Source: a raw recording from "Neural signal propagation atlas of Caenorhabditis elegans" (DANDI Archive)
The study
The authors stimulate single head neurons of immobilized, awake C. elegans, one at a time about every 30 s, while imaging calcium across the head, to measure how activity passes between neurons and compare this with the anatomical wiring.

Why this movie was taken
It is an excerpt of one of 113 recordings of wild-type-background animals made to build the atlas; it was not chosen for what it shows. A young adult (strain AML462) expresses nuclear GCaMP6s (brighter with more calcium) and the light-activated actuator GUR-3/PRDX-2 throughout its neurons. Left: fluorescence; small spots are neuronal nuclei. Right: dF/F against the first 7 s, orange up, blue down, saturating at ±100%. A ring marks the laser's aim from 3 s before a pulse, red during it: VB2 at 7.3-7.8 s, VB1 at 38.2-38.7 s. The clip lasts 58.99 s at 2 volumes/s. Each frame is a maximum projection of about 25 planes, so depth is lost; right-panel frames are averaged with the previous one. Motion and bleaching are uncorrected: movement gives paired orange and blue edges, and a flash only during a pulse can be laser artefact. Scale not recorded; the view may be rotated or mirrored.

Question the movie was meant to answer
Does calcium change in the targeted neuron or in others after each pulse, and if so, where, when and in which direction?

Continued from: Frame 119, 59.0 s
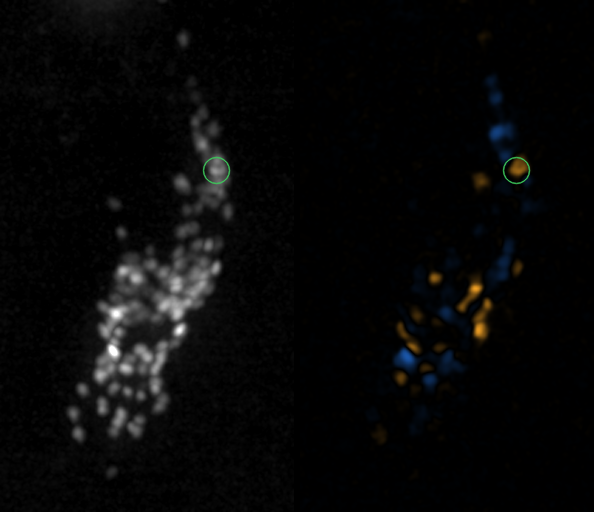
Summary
Worm head neurons signal through synapses, gap junctions and neuropeptides. Here, light on GUR-3/PRDX-2 should depolarize one neuron at a time while nuclear GCaMP6s reports calcium. The network looked mostly quiet at first. Stray glows suggest that VB2 was lit near 5.5 s and VB1 near 36.5 s, both about 1.7 s earlier than stated.

VB2's calcium rose from 9-10 s, held a plateau, faded from about 30 s and neared baseline after 42 s. Two ganglion neurons followed (from 11 and 12-13 s), and VB1 gained weakly (13 s). A neuron anterior to the presumed nerve ring switched on at 21.0 s, while one beside the ring and a second anterior neuron climbed gradually from about 20-22 s. VB1 rose strongly from 40 s and stayed elevated, though weaker, at 59.0 s.

Such long signals suggest continuing calcium entry, probably through slow GUR-3/PRDX-2 signalling, perhaps with network drive. Nuclear calcium kinetics could add to the delay, about three seconds in both targets. Activity elsewhere outlasted VB2's plateau, so it may reflect recurrent, peptide-driven or spontaneous activity.

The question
The movie answers partly. Calcium clearly increases in both targets after their light: VB2 is high at 18.0 s, and VB1 at 48.0 s. Both signals appear seconds after the light and remain confined to the target, so they are not laser flashes.

Whether the activity spreads is unresolved. Two dense-ganglion neurons are high with VB2 at 18.0 s, when VB1 is also modestly up; by 35.0 s neurons anterior to and beside the presumed ring are also active. They follow VB2's pulse, but one pulse cannot separate propagation from spontaneous activity. VB1 gains no convincing follower, only further strengthening of neurons already active, and VB2 stays near baseline at 48.0 and 59.0 s. A chain neuron falls to about a quarter to a third of its starting level, smoothly and in place, so its calcium probably dropped; the fall began before VB2's light and does not show evoked inhibition.

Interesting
1. VB1 gains weakly while VB2 is active, yet VB1's own rise does not visibly re-excite VB2. Rectifying or weak coupling, a refractory VB2 or shared input to both could explain this. I am fairly sure of both observations, though crowding in the chain could blur VB1 and VB2's baseline contains laser glow. Repeated pulses in both orders, with and without gap-junction mutations, would test it.

2. The second anterior and ring-side neurons strengthen while VB2 subsides, and stay active at 48.0 and 57.5 s. They could hold a persistent network state, perhaps peptide-maintained. The persistence is fairly secure, its cause is not. Sham pulses, NeuroPAL identification and recordings in *unc-31* mutants, which have reduced dense-core vesicle release, would help.

3. Some neurons lose signal while others gain: the chain neuron from the start, and part of the brightest nucleus beside the ring, clearly by 35.0 s. Tissue drift is too small to explain the chain neuron's loss, but near the brightest nucleus overlapping cells and depth shifts leave confidence low. These could be neurons of an opposing network state. Tracking them in three dimensions against a calcium-insensitive red marker would decide.

